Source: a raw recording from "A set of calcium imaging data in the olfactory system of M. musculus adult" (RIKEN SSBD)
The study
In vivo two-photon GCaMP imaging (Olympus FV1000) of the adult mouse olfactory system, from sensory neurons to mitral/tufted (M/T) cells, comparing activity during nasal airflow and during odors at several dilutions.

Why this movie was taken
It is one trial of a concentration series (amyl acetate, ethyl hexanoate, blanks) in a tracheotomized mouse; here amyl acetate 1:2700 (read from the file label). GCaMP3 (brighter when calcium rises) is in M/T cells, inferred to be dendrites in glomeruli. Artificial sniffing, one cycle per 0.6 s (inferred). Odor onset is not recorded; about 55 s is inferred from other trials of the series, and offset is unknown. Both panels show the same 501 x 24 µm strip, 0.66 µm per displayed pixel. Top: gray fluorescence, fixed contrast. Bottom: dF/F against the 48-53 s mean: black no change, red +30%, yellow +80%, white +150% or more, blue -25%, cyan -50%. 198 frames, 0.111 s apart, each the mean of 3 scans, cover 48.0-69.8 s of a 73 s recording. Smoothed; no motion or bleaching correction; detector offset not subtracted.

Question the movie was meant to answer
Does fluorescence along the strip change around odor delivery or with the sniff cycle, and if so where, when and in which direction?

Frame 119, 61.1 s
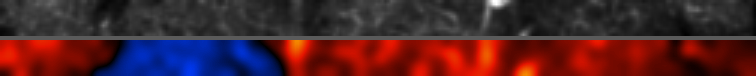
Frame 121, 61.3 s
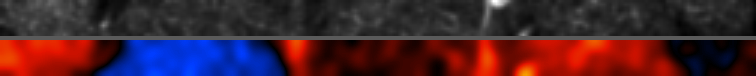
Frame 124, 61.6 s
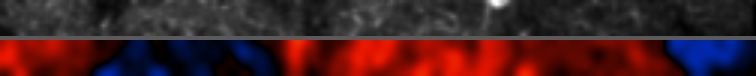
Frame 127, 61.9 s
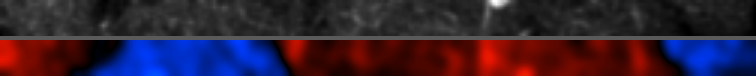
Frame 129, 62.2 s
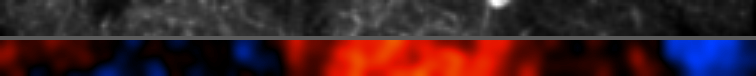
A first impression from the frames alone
Far-end M/T dendrites switch from strong excitation to lasting signal below baseline in about 1 s and nearly lose their sniff cycle. Seen: after peaks of about 56% at 60.0 s and 46% at 60.6 s, the signal drops through baseline at 61.3 s to about -15% at 61.6 s. It stays near there for 8 s with only small easings. The low region has a sharp border matching the earlier active territory. The late-phase partner, the weakly labelled glomerulus, still peaks at 61.2-61.3 s, so the loss is specific and comes first. Notes: the blank ends only about 3% low here, which argues against bleaching. Inference: delayed inhibition, loss of sensory drive after strong activation, or calcium falling below its former tonic level through after-hyperpolarization.

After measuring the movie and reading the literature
Smell-cell cluster goes quiet after odor ends
In one mouse, a cluster of output-cell branches in the smell centre fell below its resting signal and lost about 70-90% of its sniff rhythm after each of four odor trials, even one that had barely excited it, but not after one no-odor trial.

Tests that could not be run come first: there is no odor-valve trace, no imaging of sensory input, no receptor block and no repeat of any odor. What follows is therefore a described after-effect with an inferred cause.

In the amyl acetate 1:2700 trial the far-end glomerulus (G5) falls from a +0.45 peak at 60.51 s through rest at 61.28 s to a mean of -0.157 after 62.5 s. Every later frame is below the lowest pre-odor frame. About 27% of the sniff rhythm is left, with slow recovery, so the first reader's 'nearly lose' is fair and 'lost' would be too strong.

The after-effect appears in 4 of 4 odor trials (12-28% of the rhythm left) and 0 of 1 blank (85% left). The fast switch from strong excitation is 2 of 4. In ethyl hexanoate 1:8100, G5 was excited only briefly (mean +0.03), yet it settles at -0.13. Rhythm is present before each trial opened, which suggests recovery if file numbers follow recording order.

Several measurements go against my first reading. Depth grows with preceding excitation and with G3's late rise (both r = -0.75, n = 4), so I no longer claim a fixed floor. Other glomeruli also lose rhythm: G1 keeps 55% here and 41% in Aa8100, G4 25% in Ehx8100, G2 33% late in Ehx100. G5 dips to -0.13 in the blank's stimulus window, so delivery itself affects it.

Processing is an unlikely source. Averaging three scans and smoothing would blunt all glomeruli and the blank alike; the baseline is a fixed divisor; there are no identical frames or clipped pixels in G5; all five sub-strips dim; texture is kept, though less well in Ehx100 (0.88). The movie stops at 69.8 s, so the end of the effect is not seen. The absolute depth is uncertain because the detector offset remains.

The best explanation is reversible loss of ongoing airflow-paced drive near odor offset (60%). Lasting inhibition is the main rival (27%), since G3 is raised late in all four odor trials; but in Ehx8100 G5 is already low while G3 is near baseline. After-hyperpolarization is less likely (10%).

The nearest paper opened, PMC8059884, reports M/T suppression with reduced glutamate but scores it only to 500 ms after offset. What is left as new is the duration and the loss of most of the airflow rhythm, in one glomerulus of one mouse. The likely source paper, Iwata et al. 2017, could not be read and may plot these traces. I score it a new case of a known kind.

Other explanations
Lasting inhibition within or between glomeruli, about 27% as main cause. For: G3 is raised late in 4 of 4 odor trials (+0.12 to +1.01 after 66 s) and not in the blank (+0.01), and depth tracks it (r = -0.75, n = 4). Against: at 62-65.6 s G3 is only +0.02 in Ehx8100 while G5 is already at -0.14. Untested: GABA block.
After-hyperpolarization or calcium over-extrusion after excitation, about 10%. For: depth tracks excitation (r = -0.75, n = 4). Against: Ehx8100, mean +0.03 and peak +0.24, still gives -0.13; the blank dips without excitation.
Focus shift, drift, bleaching or display processing, about 3%. Against: texture kept, all sub-strips affected, blank flat afterwards, no identical frames, no cyan clipping in G5. For: lateral shifts of 0.3-0.5 px in G5 in two trials, and texture correlation down to 0.88 in Ehx100.
Loss of the sniff itself: excluded, since other glomeruli keep the rhythm in the same frames.

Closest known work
Nearest: PMC8059884, opened by keyword passages: glutamate and calcium imaging of M/T glomeruli. Same: M/T calcium suppression below baseline, usually with reduced glutamate, and biphasic responses as a category. Differs: suppression scored only to 500 ms after offset. Left as new: the suppression lasting about 8 s in three trials (about 5 s of plateau in Ehx100), with loss of most of the airflow rhythm, after all four odor trials.
PMC13116878, opened: basal glomerular activity depends on airflow-evoked and endogenous sensory firing. Differs: nostril plugging and sensory-neuron block, no post-odor effect in passages read.
PMC4585128, opened: reduced M/T glomerular odor responses for minutes after 30 s odor, attributed to peripheral adaptation. Differs: tests later odor responses, not resting level or sniff rhythm.
PMC6597857, opened: suppression of M/T signals under artificial inhalation, including in clean air. Differs: within-inhalation suppression.
PMC3578271, opened: offset and inhibited responses in juxtaglomerular cells. Differs in cell type.
PMC3610170, PMC8275716, PMC8127944, opened: M/T odor dynamics; no matching after-effect in passages read.

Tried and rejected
Claim that depth is independent of excitation and marks a floor of silence: rejected by the check (r = -0.75, n = 4; rhythm left in 3 of 4 trials).
Claim that only G5 is affected: rejected.
Gray panel as dF/F: not used for size, because display offset removal exaggerates it (-40% vs -15%).
Automatic first-deviation timing: found G5 in two trials (61.06, 61.17 s) but missed obvious transitions, so its 'none' results are not evidence.
Proving that G5 leaves before odor offset: not possible without the valve record.
G4 bleeding into G5: in Aa2700 the residual G5 rhythm (148 to 172 deg) is nearer its own pre-odor phase (144) than G4's (88-95), a check.

